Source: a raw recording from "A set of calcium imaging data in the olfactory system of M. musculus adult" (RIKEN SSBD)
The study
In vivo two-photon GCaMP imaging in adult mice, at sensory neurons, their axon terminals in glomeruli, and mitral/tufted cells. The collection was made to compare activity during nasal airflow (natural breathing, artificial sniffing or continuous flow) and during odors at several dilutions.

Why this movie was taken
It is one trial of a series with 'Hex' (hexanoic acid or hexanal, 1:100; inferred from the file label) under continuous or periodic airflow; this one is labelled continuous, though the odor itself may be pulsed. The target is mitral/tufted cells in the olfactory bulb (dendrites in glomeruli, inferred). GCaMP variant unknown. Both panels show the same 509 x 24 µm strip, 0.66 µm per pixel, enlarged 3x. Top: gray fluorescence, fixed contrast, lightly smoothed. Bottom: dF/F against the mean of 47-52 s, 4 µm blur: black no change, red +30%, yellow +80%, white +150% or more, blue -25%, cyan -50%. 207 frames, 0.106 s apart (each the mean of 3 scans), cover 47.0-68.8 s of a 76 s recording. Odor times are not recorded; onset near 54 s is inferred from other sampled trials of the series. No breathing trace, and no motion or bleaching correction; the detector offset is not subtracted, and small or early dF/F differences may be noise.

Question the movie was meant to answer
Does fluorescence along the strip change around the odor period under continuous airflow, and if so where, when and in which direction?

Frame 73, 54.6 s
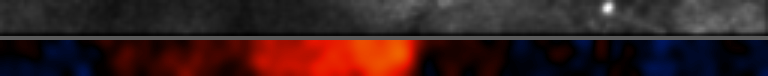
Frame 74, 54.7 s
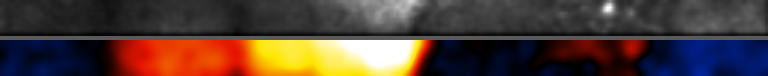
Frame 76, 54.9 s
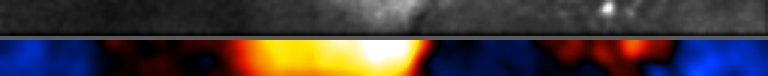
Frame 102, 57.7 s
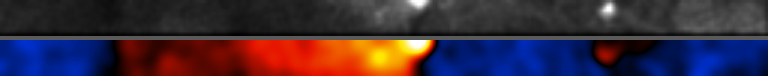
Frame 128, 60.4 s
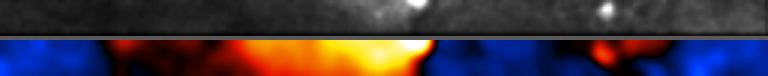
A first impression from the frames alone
Metronomic 0.61 s calcium waves in two glomeruli although airflow is labelled continuous. Seen: ten waves with nearly constant crests in the main glomerulus, joined without delay by a shallower neighbour, and no such beat there before or after. Known: continuous flow should remove most sniff-locked rhythm. Inference: the odor was probably pulsed at the artificial-sniff period. Residual breathing or bursts of external tufted cells entrained only during odor remain possible. If the beat did not come from the valve, it would be an odor-gated network rhythm.

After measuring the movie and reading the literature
Glomeruli follow a 0.6-second odor pulse clock
Two smell-processing patches in a mouse's brain flashed ten times at a regular 0.6-second beat while an odor was on and air was labelled as steady, most likely because the odor itself was puffed at about the rate the equipment uses for artificial sniffs.

First, what is missing: there is no odor-valve, odor-sensor, flow or breathing trace, and no steady-odor trial. The beat is seen; its cause is inferred. Everything below concerns two glomeruli in one field, probably one animal.

In the continuous-airflow movie the main glomerulus brightens ten times between 54.73 and 60.23 s, and its weaker neighbour does so with it. Together with the second continuous trial this is 40 of 40 expected patch-beats. Periods are 0.604 and 0.601 s. Outside the odor the same fit finds about 0.01, against 1.23 in the main glomerulus. The signal drops about a hundredfold within 40 display pixels (27 um), with no repeated frames and no saturation in the main patch. The bright dot's centroid moves by less than 1 um, too little to create such changes. Averaging three scans per frame could alias a fast rhythm, but only at about a fifth of its size.

Both periodic-airflow trials also give ten odor beats, at 0.601-0.605 s, on top of a 0.597-0.598 s air clock before odor. The agreement is close but not exact: main-glomerulus intervals do not overlap the air-clock intervals. Because the same 1% offset appears in the periodic trials, I suspect the changing wave shape.

A patch next to the main glomerulus reports airflow. Under periodic air it swings about 0.2 without odor and 0.05 while odor suppresses it. Under continuous air during odor it gives 0.009 and 0.006; an injected 0.05 beat is recovered. So large air pulsation is unlikely. Yet 0.009 in this movie is above its comparison frequencies, so small flow transients remain possible. The right patch also shows a slow rhythm outside odor in this movie, at 1.2-1.4 Hz, in 2 of 4 windows over two trials. This could be breathing, and shows the strip is not wholly free of rhythm, but it is not the 1.66 Hz beat.

The best explanation is that odor was pulsed at about the sniff period into near-steady air, and glomeruli followed. I lower this to about 90%. Flow transients get about 6%, breathing and an intrinsic odor-gated rhythm about 2% each.

The record itself warns that the odor may be pulsed. The probable source, Iwata and colleagues 2017, could not be opened; the label suggests its Figure 8/S8 covers these trials. The nearest paper opened, PMC9145232, already shows mouse mitral/tufted cells following odor pulses at 2-20 Hz, and PMC3027679 shows continuous flow imposing no slow rhythm in rats. What remains is an ordinary, well-measured example of stimulus following.

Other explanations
1) Small flow transients or pulsating total airflow at each odor pulse: about 6%. For: a tiny 0.009 beat in the airflow patch in 1 of 2 continuous trials; that patch is suppressed by odor (F 0.84 of baseline), and beats below about 0.01 could be missed. Against: no beat of the 0.05 size seen in periodic trials.
2) Residual breathing: about 2%. For: in this movie the right patch (x 690-755) carries a slow rhythm outside odor, 0.064 at 1.42 Hz and 0.078 at 1.22 Hz, above the shuffled 95% level of 0.052-0.053; so continuous air does not make the whole strip free of slow rhythm. This is 2 of 4 windows, both in this movie; Hex_26 is below threshold in both. The shuffle ignores slow correlation. Against: its frequency is not the beat's, and the beat has the same period and count in 4 of 4 trials.
3) Odor-gated intrinsic rhythm (e.g. external tufted bursts): about 2%. Against: fixed count of ten and period within 1% of the machine clock in all trials. Not testable without a steady-odor trial.
4) Imaging or averaging artefact: under 1%. Each frame averages 3 scans at about 28 Hz. A rhythm near 7.8 or 11.1 Hz could alias to 1.66 Hz at 0.23 or 0.19 gain, needing a several-fold larger raw swing, and the true 0.6 s air clock is reported correctly in periodic trials.

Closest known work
Nearest opened: PMC9145232 (passages): mouse mitral/tufted cells follow odor pulses from 2 to 20 Hz. Same: bulb output neurons track pulsed odor, with controls for flow. Differs: electrophysiology, animals breathing, single cells, faster pulses. Left as new here: only a glomerular calcium example at 1.66 Hz under imposed continuous flow, and even that is probably in the source.
PMC3027679 (passages): continuous nasal flow gave no slow LFP rhythm in rats. Same: steady air abolishes most of the rhythm. Differs: rat, LFP and units; no pulsed odor on continuous flow in the passages read.
PMC6597857 (passages): calcium imaging with artificial inhalation at 0.25 Hz; no such pulsed-odor condition in the passages read.
PMC7378796 and PMC13116878 (passages): cite Iwata 2017 for sniff-locking and airflow responses.
PMC8127944 (not opened; search listing only): mitral/tufted activity follows plume dynamics.

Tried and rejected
Absolute phase as proof of an external clock: phases differ by up to about 95 deg between trials, roughly following the 0.14 s spread in onset; dropped, as a reset oscillator would look alike. Exact period identity: rejected, agreement is about 1% and intervals do not overlap in the main patch. My earlier statement that the airflow patch was no more than noise: narrowed, since 1 of 2 trials shows a tiny beat. My earlier pixel scale for tissue shift was too small by 3x; corrected here. Recurring interval order in the neighbour is read as sampling interpolation. The right patch beats at 0.054-0.066 during odor under continuous air, roughly out of phase with the main patch; its off-odor level reaches 0.052, so no claim is made.

